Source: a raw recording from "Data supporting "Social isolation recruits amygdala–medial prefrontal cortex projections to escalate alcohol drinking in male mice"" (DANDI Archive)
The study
The authors image neurons of the basolateral amygdala (BLA) or medial prefrontal cortex in male mice, before or during social isolation, in a cued two-bottle drinking task or a resident-intruder task. They ask how isolation and the amygdala-prefrontal pathway relate to alcohol drinking and to neural responses to alcohol and social contact.

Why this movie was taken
It is one trial (1 of 30) of one of many such sessions, 15% alcohol versus water, before isolation, in freely moving mouse Cohort10-M5-1; it was not chosen for its content. BLA neurons express GCaMP7f (brighter when a neuron is active), imaged by one-photon miniscope through a GRIN lens. Left: background-filtered fluorescence. Right: each pixel minus its 25th percentile in this clip (a difference, not dF/F). There are 200 frames, 0 to 59.7 s, each averaging 3 raw frames (about 0.3 s per frame). Cue light at 9.8 s, signalling about a minute of access to both bottles; alcohol licks: 1 at 21.3 s, 45 from 38.0 to 43.2 s; water licks: 5 from 30.1 to 31.2 s. No scale; motion and bleaching not corrected by the preparers; the view may be rotated or mirrored.

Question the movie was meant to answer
Does BLA activity change around the cue or the alcohol and water licks, and if so in which cells and when?

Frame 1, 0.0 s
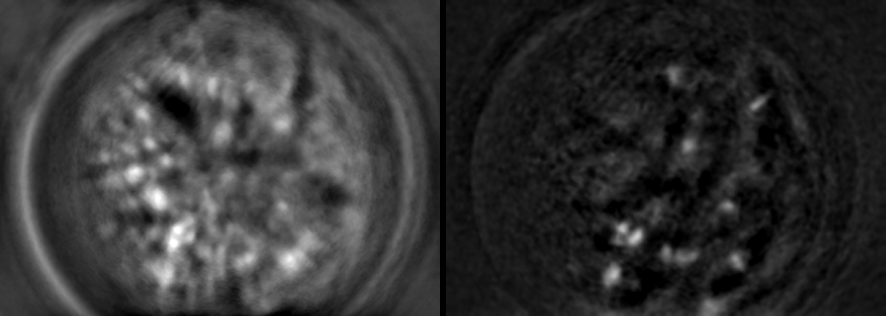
The basolateral amygdala tags cues, tastes and social stimuli with value. Most of its neurons are glutamatergic projection cells, restrained by local GABAergic interneurons, and they send output to targets including the prefrontal cortex and nucleus accumbens. In other work, they fire sparsely, with different subsets responding to rewarding or aversive events. When a cell spikes, calcium enters through voltage-gated channels and GCaMP7f brightens; the signal outlasts the spikes, so it shows when a cell was recently active, not each spike. The label alone does not separate projection cells from interneurons here.

The trial probes whether the cue, or licking alcohol or water, recruits particular cells in a mouse not yet isolated. Now, almost 10 s before the cue, the network is already active without any task event. Many labelled somata crowd one side of the field, between dark gaps that are probably blood vessels, but only about ten spots stand clearly above their own low level for this clip. The strongest are a tight cluster of probably two or three cells and another cell close by. This looks like sparse spontaneous activity, perhaps tied to movement or expectation, though one frame cannot exclude slow bleaching or tissue shift. These cells set the baseline for judging later responses.

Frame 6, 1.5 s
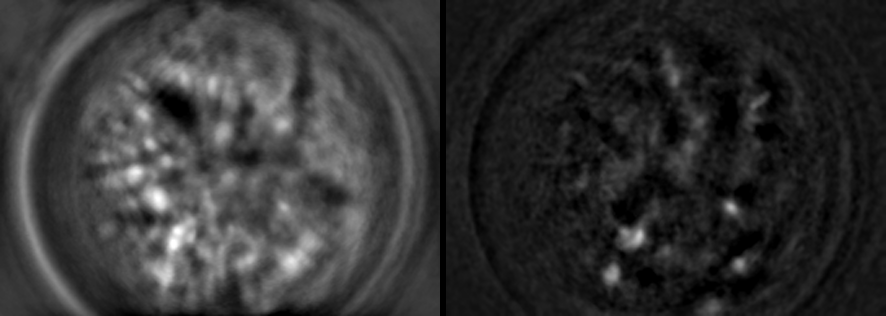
The amygdala's spontaneous activity is probably tapering in several cells while another picks up, still more than 8 s before the cue. The pair of spots beside the bright cluster loses about 40% of its signal within 0.9 s. The cell near the centre of the field loses about a third in that time and is still falling at 1.5 s. That is slower than the few hundred milliseconds over which GCaMP7f decays after brief firing in other work, so either these cells' firing tapers instead of stopping, or calcium is cleared slowly here. Meanwhile a small, isolated cell on the far side of the field, already active, brightens by 0.9 s and holds, suggesting renewed spiking. The main cluster stays bright and its close neighbour dims slightly, which fits continued firing or slow clearance.

Part of the change falls between 0.3 and 0.6 s, when the tissue also shifts slightly, so head movement may exaggerate the first step. These fluctuations cannot be responses to the cue or licks.

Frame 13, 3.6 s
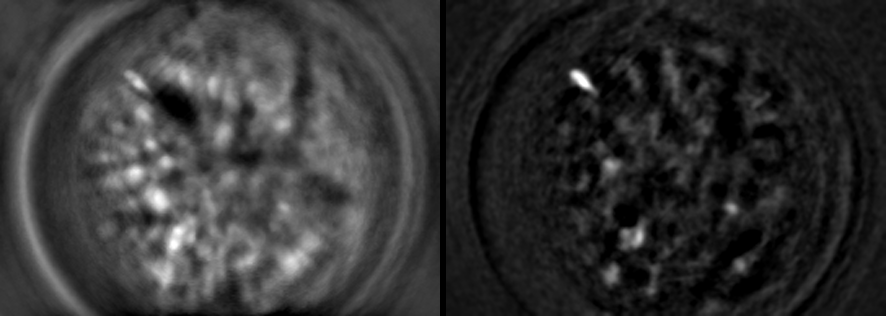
A neuron that was nearly silent has become the most active cell in view, still about 6 s before the cue. This elongated cell beside the large dark gap starts to brighten at about 1.8 s and is still climbing at 3.6 s. GCaMP7f rises much faster than that after a brief burst in other work, so calcium is probably building up from repeated spiking over about 2 s. Its tapered shape may include a proximal dendrite, or reflect distortion near the lens edge.

A second, rounder cell on the densely labelled side switches on abruptly at 3.0 to 3.3 s and holds, and a cell near the far margin also begins to rise. The main cluster, its close neighbour and the isolated far-side cell dim a little, possibly because they are firing less. The tissue shifts around 3.0 s, but only by a small fraction of a cell's width. That could account for the slight dimming but not for the new cells. Strong, cell-specific activity therefore needs neither cue nor lick; its trigger is unknown.

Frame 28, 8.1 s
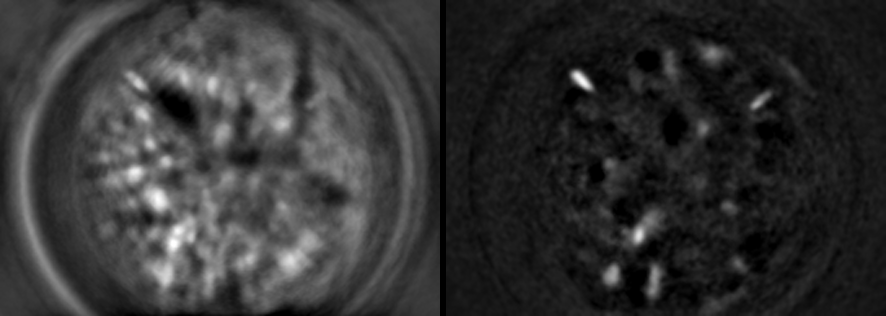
The amygdala is adding active neurons one by one, still before the cue. The elongated cell beside the large dark gap reaches its peak at about 4.5 s and then falls smoothly, losing nearly a third by 8.1 s. Its main calcium entry is therefore probably over, although a tail lasting seconds is far slower than GCaMP7f normally decays. Slow calcium clearance and gradually falling firing would look the same here.

On the opposite side of the field, a slender cell that was moderately active from the start rises sharply from 4.8 to 6.0 s, suggesting a fresh burst. The main cluster's close neighbour brightens again at 5.7 to 6.6 s, and a cell near the far margin climbs gradually until about 7 s. The rounder cell on the densely labelled side fades. These staggered rises argue against one shared input switching the population on, and suggest separate drives or intrinsic fluctuations.

Between 6.6 and 8.1 s a diffuse patch beside the main cluster, perhaps defocused cells, and an elongated spot near the field edge also rise. The tissue moves too little to create them. Anticipation of the cue is possible, but one trial cannot show it.

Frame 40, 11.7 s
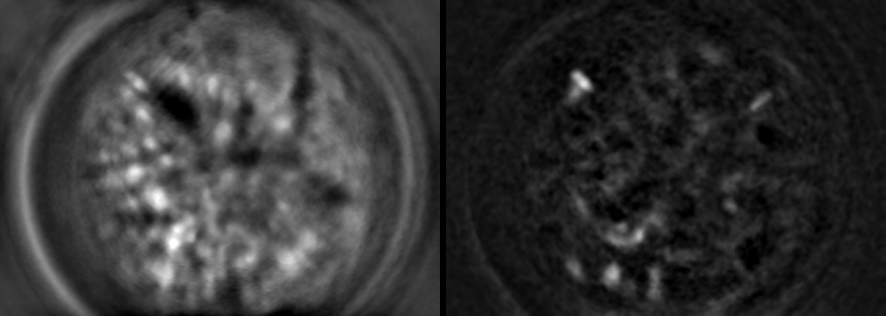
The cue arrives at 9.8 s, and little changes at first; from about 1 s later, several amygdala neurons start to rise on both sides of the field. On the densely labelled side the cell near the field edge climbs from 10.2 s, a neighbour beside the elongated cell from 10.5 s, and the slender cell from 11.1 s. Mid-field and sparsely labelled cells follow weakly by 11.7 s. A delay of 1 s or more is long for a sensory response to light and fits orienting or starting toward the bottles, although chance overlap of ongoing turnover is possible.

One small, isolated cell on the sparsely labelled side gains about half again in signal between 9.3 and 9.9 s, then declines from 10.8 s. It already rises in the image that spans cue onset, as the tissue also shifts, and it was active earlier, so it is a weak candidate for a cue response.

The cells already active carry on: the elongated cell tapers smoothly, the cluster's close neighbour persists, and the slender cell opposite fades. A curved patch joins the main cluster by 8.7 s, about 1 s before the cue, so the cue did not start it.

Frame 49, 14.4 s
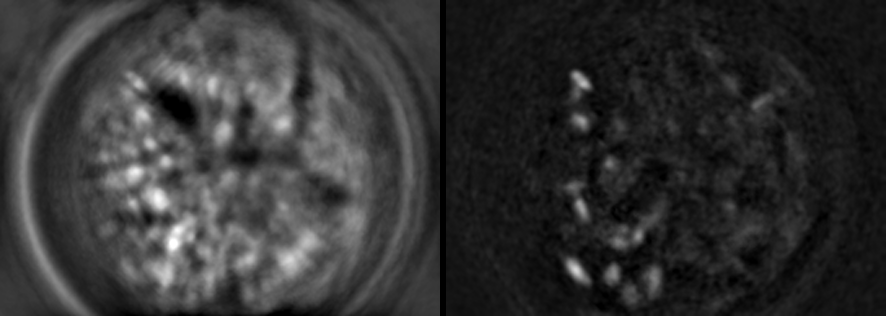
With the cue on and no licks yet, the amygdala produces a near-joint rise in at least ten neurons on both sides of the field. Most begin between 11 and 12 s, about 1 to 2 s after cue onset, and level off by about 13 s. On the densely labelled side they include a slender cell, a round cell below the elongated one, and the neighbour beside the elongated cell. A mid-field cell and several weaker cells on the sparsely labelled side rise over the same time. Taken over all cells, signal climbs by about a quarter from cue to 13.5 s, so overall activity does increase.

After 13 s most of these cells taper, while the spot near the field edge keeps climbing to become one of the strongest signals. The crescent, the elongated cell and the slender cell opposite decline smoothly.

The tissue hardly moves during the rise, so it is probably real calcium. Such timing suggests a shared drive, perhaps approach to the bottles or expectation, more than a fast sensory response. With this much ongoing turnover, though, a similar overlap could still arise by chance in one trial.

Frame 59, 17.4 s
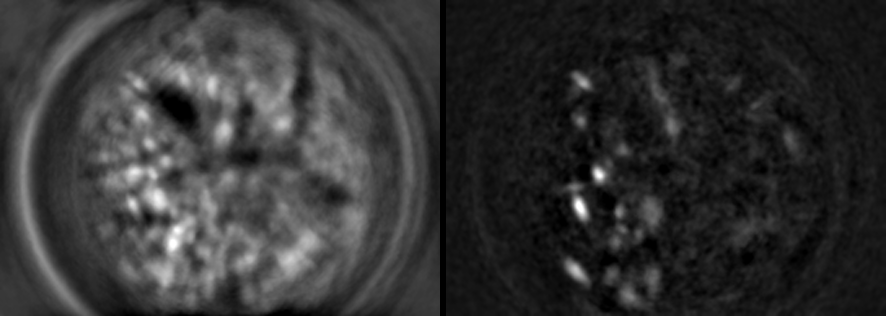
The amygdala moves from one newly active neuron to many in the wait before the first lick, still 4 s away. On the densely labelled side, a compact round cell starts at about 15 s and is among the brightest by 17.4 s, a climb that suggests calcium accumulating from repeated spiking. From 16.5 s the others join within less than 1 s. The slender cell below it, which had been dimming, doubles its signal between 16.5 and 16.8 s, as if a new burst began after a lull. A small round cell and a further cell on that side begin to rise, and so do a mid-field soma and the thin strip leading away from it.

Onsets this close, in cells spread from the densely labelled side to mid-field, suggest a shared drive, with the compact round cell leading. The tissue is nearly still, so the mid-field streak is better explained by calcium than by movement along a vessel.

Where the crescent faded, a broad rounded patch rises by 16.5 s, probably defocused cells. The elongated cell and the round cell beneath it keep tapering. Preparation to drink could supply the drive, but this timing alone cannot show it.

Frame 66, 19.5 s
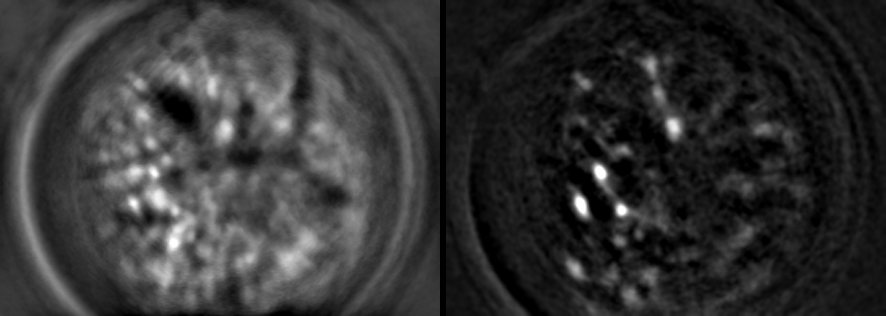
The amygdala shows its strongest joint rise so far, about 2 s before the first lick. Between 17.4 and 19.5 s the compact round cell, the slender cell and a small round cell on the densely labelled side all keep climbing steeply, together with the mid-field soma and the beaded strip leading away from it. Over all cells, signal is now more than 40% above its level at the cue. Rises of this size overlapping so closely would be unusual if the cells varied independently, so a common drive is likely. Approach to a bottle, expectation or arousal could supply it, but the mouse's behaviour is not shown.

The strip rises almost in step with the soma, yet its middle bead hardly took part in the rise after the cue that the soma and the strip's far end shared. That fits a row of co-active cells better than one dendrite filling with calcium.

The broad patch and the field-edge cell fade, and two cells on the sparsely labelled side start to rise from about 18 s. Tissue shift at 19.5 s makes the mottling opposite less certain, but the main rises began well before it.

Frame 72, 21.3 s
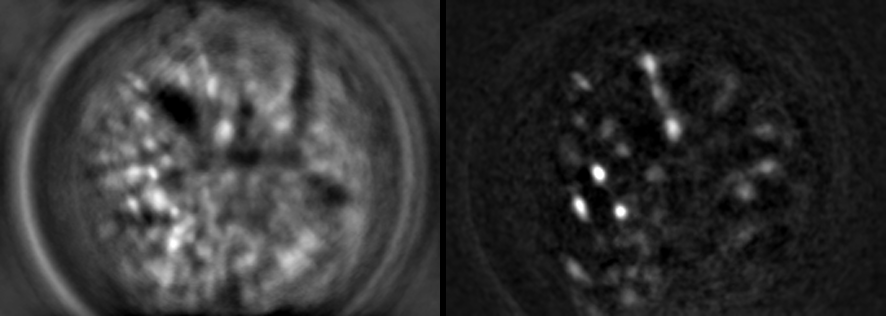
The amygdala's joint rise levels off by about 20.5 s, before the first alcohol lick at 21.3 s. On the densely labelled side, the slender cell peaks at about 19.2 s and has lost about a fifth by 21.3 s, and the compact round and small round cells reach their peaks. The mid-field soma and the strip's far end also level off at about 20 to 21 s as the rim shifts back and forth, which strengthens the case for real calcium signal. Calcium entry in this group therefore probably ends before the lick, so licking or taste did not drive it. Their brightness at the lick need not mean continued spiking, because signals in this field fade only slowly.

A few weaker cells join: one near the centre from about 19.5 s, and two on the sparsely labelled side that climb through 21.3 s. They are still rising as the lick falls, so approach or ongoing turnover must have started them. Any taste response would show only in later frames.

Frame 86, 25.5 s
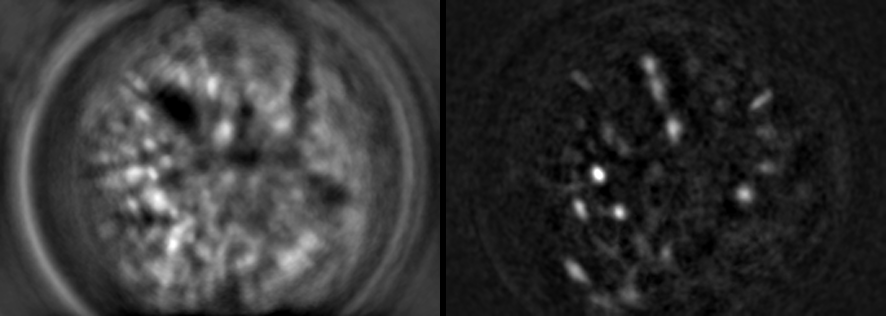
The first alcohol lick brings no population-wide rise in the amygdala; over the next 4 s, most of the pre-lick group fades and one cell clearly brightens. That cell, slender and on the sparsely labelled side, begins at about 22.2 s and peaks by 23.7 s. Its onset, about 1 s after the lick, could reflect taste, tongue movement or leaving the spout. It lies where the slender cell rose sharply at 5 s, long before the cue, so the same neuron is also active without licking and this is weak evidence for an alcohol response. A round cell on the same side keeps climbing to about 24.9 s, but it was already rising from 18 s, so the lick cannot have started it.

On the densely labelled side, the slender cell, the compact round cell and the small round cell dim gradually, the slender cell fastest. The mid-field soma and strip fade too. Smooth fading after one rise fits slow calcium clearance as well as slowing spiking, so it does not show that pre-lick firing outlasts the lick. From about 24.6 s the field-edge cell brightens again. One lick cannot separate alcohol coding from ongoing turnover.

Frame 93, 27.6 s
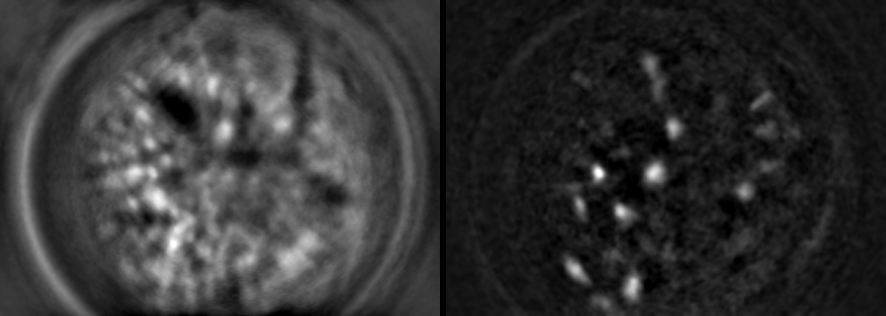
Two neurons switch on within about half a second of each other, some 4 to 5 s after the single alcohol lick and more than 2 s before the first water lick. A cell at the far edge of the densely labelled side starts first, at about 25.5 s. A neuron near the centre of the field follows from about 26 s and ranks among the strongest signals by 27.6 s. Both climb steadily for about 2 s, as expected if repeated spiking keeps adding calcium. The central neuron was already weakly active from 19.5 s, before any lick, so this is its second and stronger rise. The field-edge cell, brightening since about 24.6 s, also reaches a second peak. The small round cell gains a dimmer shoulder on one flank, probably a neighbouring or deeper cell.

Meanwhile the compact round cell, the slender cell below it, the beaded strip and the round cell on the sparsely labelled side dim smoothly, which fits slow calcium clearance after earlier rises.

The delay makes a direct response to the alcohol lick unlikely. Moving toward the water bottle could recruit these cells, as could ongoing turnover.

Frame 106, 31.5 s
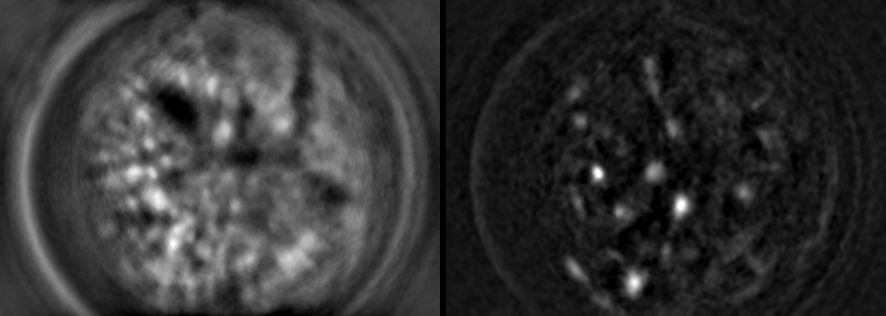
The amygdala recruits a few cells just before and during the five water licks, without a population-wide response. The clearest candidate lies beside the central cell. It starts to rise at about 29.4 s, is near half of its final height when licking begins at 30.1 s, and peaks by 31.5 s, just after the last lick. Its climb suggests repeated spiking that begins about 0.7 s before the first lick and continues through the bout, so approach or expectation must start it even if licking or water taste then adds to it. A thin process appears with its soma, probably a proximal dendrite, although a weak spot farther along may be another cell.

Two already active cells on the densely labelled side, the compact round cell and one near the field edge, dim until about 29.4 s and then rise together from 29.7 s, again before the first lick. Their shared timing supports a common drive linked to approach.

Earlier, at about 27.9 s, the round cell below the elongated one brightens abruptly for a second time, while the central cell begins a smooth decline. One bout cannot separate water coding from turnover.

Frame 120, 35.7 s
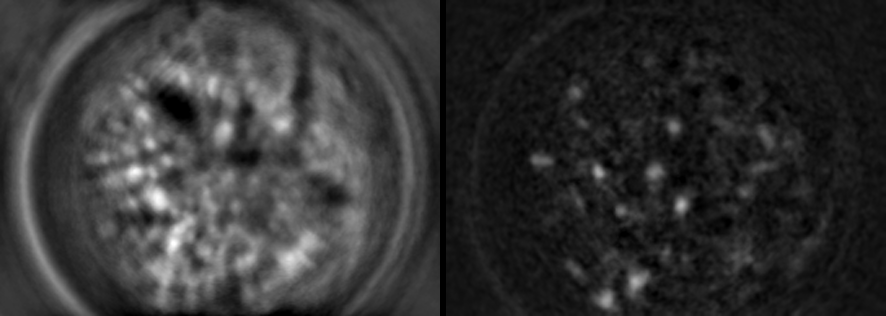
Signal in the neurons most active around the water licks fades smoothly over the 4 s after the bout instead of switching off. The candidate water-lick cell loses about 40% from 31.5 to 35.7 s, and the compact round cell about a third. GCaMP7f usually clears faster than this. Yet many cells in this field fade at a similar slow rate after a single rise, so slow calcium clearance explains the tail as well as spiking that outlasts the water. The round cell beside the candidate changes little, which argues against bleaching or a focus change across the field.

Between 34.5 and 35.1 s four cells begin to rise within about half a second. Two lie at the edge of the densely labelled side, and a weaker one is the main cluster's close neighbour. The fourth is the small, isolated cell on the sparsely labelled side that was active before the cue. They could share input as the mouse approaches the alcohol bottle, about 3 s before that bout, or this may be more turnover.

The thin process and the beaded strip both fade by 33.0 s as the rim residual drops, and the strip faintly returns with it, so tissue shift probably contributed to both.

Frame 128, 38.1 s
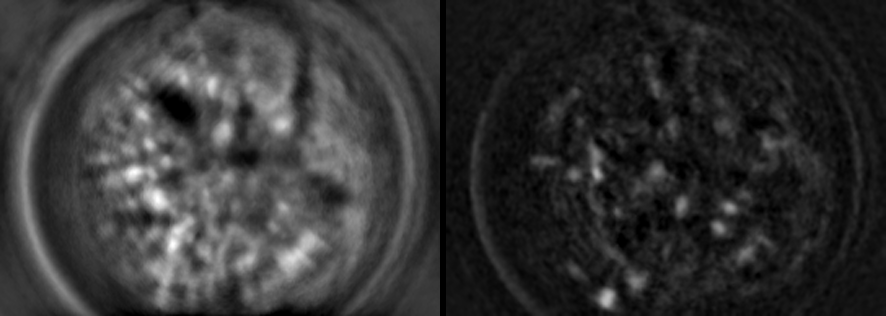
The amygdala builds up activity in a few neurons on both sides of the field before the long alcohol bout, while the rest shows no general rise. On the sparsely labelled side, the small, isolated cell that was active before the cue is already rising when this interval begins, and keeps climbing to a peak just before the first lick at 38.0 s. A second cell just below it starts only at about 36.6 s and peaks by 37.8 s. Spiking therefore probably began in both before the lick, so neither lick nor taste started them. Their onsets lie almost 2 s apart, which fits separate recruitment better than one sudden shared input. Approach to the spout or expectation could drive them, but so could the ongoing turnover.

On the densely labelled side, the cell at the edge peaks at about 36.9 s, and an elongated signal beside the compact round cell rises from 35.4 to 36.6 s, then tapers, as a real cell would. Streaks and rim residual at 36.9 and 38.1 s blur its outline.

The candidate water-lick cell keeps fading, so its signal, though not necessarily its firing, has outlasted the water licks by about 7 s.

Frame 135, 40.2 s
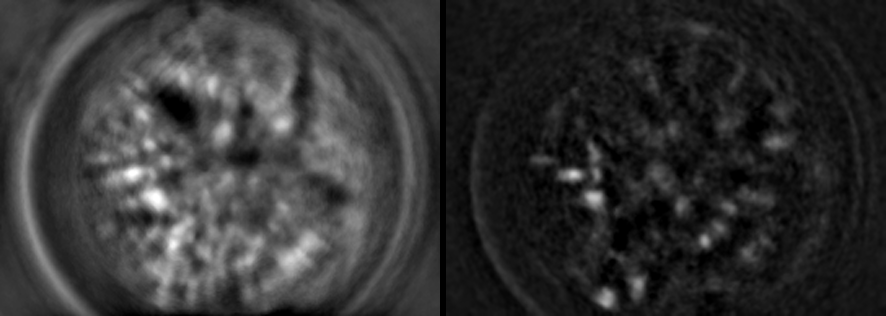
Three neurons become strongly active in sequence during the first 2 s of the alcohol bout, while the rest of the amygdala shows only weaker rises. On the densely labelled side, a cell beside the compact round cell begins at about 37.8 s, as licking starts, and is among the brightest by 39.6 s. Another cell, just below the compact round cell, is silent until 38.4 s and bright by 39.6 s. A third, below the pair recruited before the bout, rises from about 39.0 s and is still climbing at 40.2 s. The second and third begin about 0.7 to 1 s into continuous licking, which makes them the better candidates for a drinking response.

Taste, swallowing or tongue movement could drive these cells, but turnover remains possible. The tissue holds a steady position through this part of the bout, so movement does not explain the staggered onsets.

The pre-bout pair fades gradually, as does the candidate water-lick cell. Their rises ended before or as licking began, which fits approach or expectation better than consumption, though the slow fading itself says little, since other cells fade alike after a rise.

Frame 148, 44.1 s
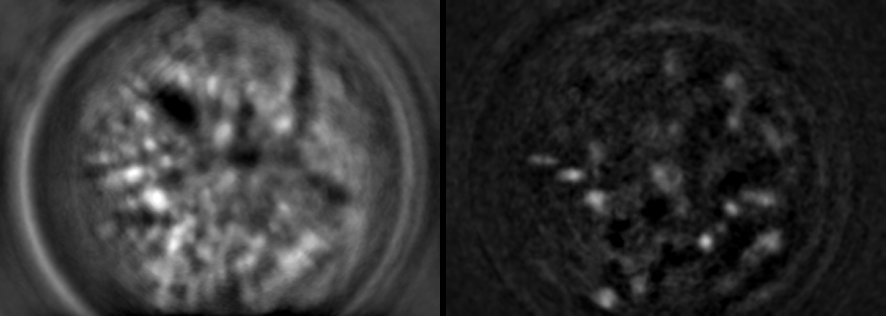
Drinking engages the amygdala through a few early cells whose signal lingers and a few late-joining ones, with no general rise. On the sparsely labelled side, the cell below the pre-bout pair strengthens to a peak at about 41.4 s, then loses about a quarter by 44.1 s while licking still runs to 43.2 s. Its calcium entry therefore probably slows before drinking ends. Farther out, a round cell that rose weakly as licking began steps up again from 41.4 to 42.9 s, and a weaker neighbour climbs over the same period. Several seconds into the bout, accumulating taste or ingestion signals could recruit them, but so could turnover.

The upper cell of the pre-bout pair, which had been fading, brightens again from 43.5 s, just after the last lick. The tissue is shifting back then, so the first step is uncertain.

The two bright cells on the densely labelled side hold until the end of licking, then begin to dim. A broad, ring-like outline near the centre sharpens without gaining signal, so it is probably a focus or position effect. The beaded strip fades as the head-position offset ends, which probably explains part of that loss.

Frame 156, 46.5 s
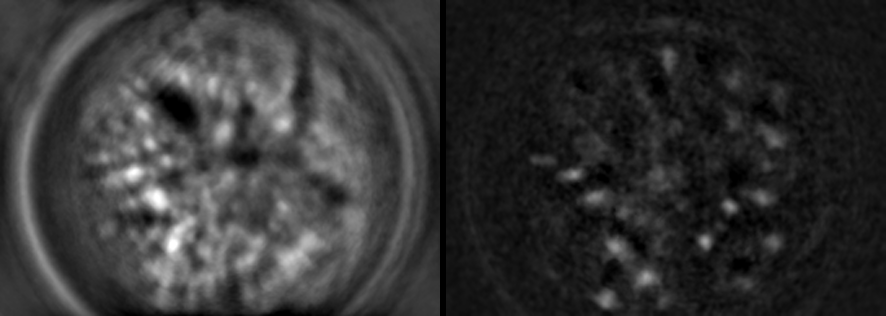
After the alcohol bout, the amygdala adds a few active neurons as the earlier set declines unevenly, with no sign of a general shutdown when licking stops. On the densely labelled side, a cell near the field edge climbs from about 45.0 s to a plateau by 46.2 s, and a neighbour follows from 45.6 s; both rank among the strongest signals by 46.5 s. Their rises come after the strong movement at 44.4 s has eased, favouring real spiking over tissue shift. Lingering taste, swallowing or leaving the spout could drive them, but so could turnover.

A cell near the opposite margin strengthens by 45.0 s, and the small round cell on the densely labelled side also gains. On the sparsely labelled side, the upper cell of the pre-bout pair has risen by more than half since the last lick and holds that level as the tissue steadies, so it has probably fired anew. The cell below the pair keeps fading instead. Two neighbouring cells thus diverge after drinking, which a shared tissue shift cannot explain.

The ring-like signal near the centre fades slightly as the dark patch beside it fills in, consistent with a tissue or focus shift.

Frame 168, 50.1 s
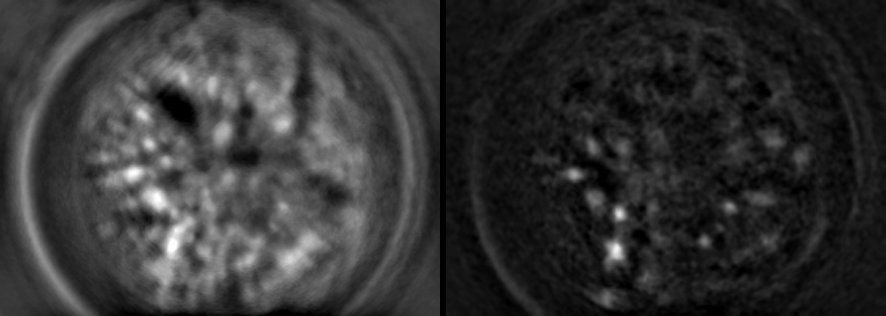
Several seconds after drinking, the amygdala concentrates activity in two nearby neurons while much of the set active after the bout winds down. On the densely labelled side, one of the two late cells from 46.5 s, or a close neighbour, levels off and then climbs again from about 48.6 s to become the brightest signal by 50.1 s. Its outline changes from slanted to upright, so a second overlapping cell may be contributing. A compact cell nearby rises from 48.3 to 49.5 s. It lies where the small round cell was strongly active before the first alcohol lick, so the same neuron is probably firing again. Rises lasting over 1 s suggest repeated spiking.

The other late cell fades, as do the cell below the pre-bout pair and, more strongly, the round cell on the sparsely labelled side. Such smooth fading fits slow calcium clearance as well as slowing spiking.

The near-joint rise, over 5 s after the last lick, fits post-ingestive signals or new movement, but also turnover. The compact cell's earlier rise came with no lick at all, so alcohol is not needed to drive it. Rim residual grows to 50.1 s, but the compact cell's main rise came before the strongest residual.

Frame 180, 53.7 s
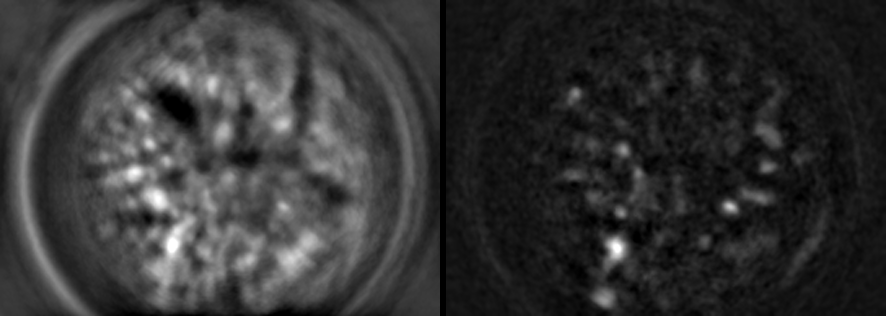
Seven to ten seconds after the last lick, several amygdala neurons on both sides of the field begin to rise within about 2 s of each other, while one strongly active neuron stays dominant. The late cell on the densely labelled side still gains slightly until about 51 to 52.8 s, so its calcium entry probably continues at least until then. The compact cell beside it fades steadily, which suggests that their near-joint rise did not reflect a lasting shared drive.

From 51.3 to 53.4 s at least eight cells rise. On the sparsely labelled side they include the small, isolated cell that had risen before the bout, with two cells farther out. On the densely labelled side they include a cell beside the large dark gap and one at that side's edge. These last two strengthen smoothly over several frames, too much and too steadily for the small tissue shift, so new firing is likely. Renewed movement or delayed effects of drinking could supply a shared drive, but ongoing turnover is enough to produce this overlap.

A mid-field cell switches on abruptly at 50.1 to 51.0 s, then fades and becomes diffuse, while the partner of the isolated cell stays faint.

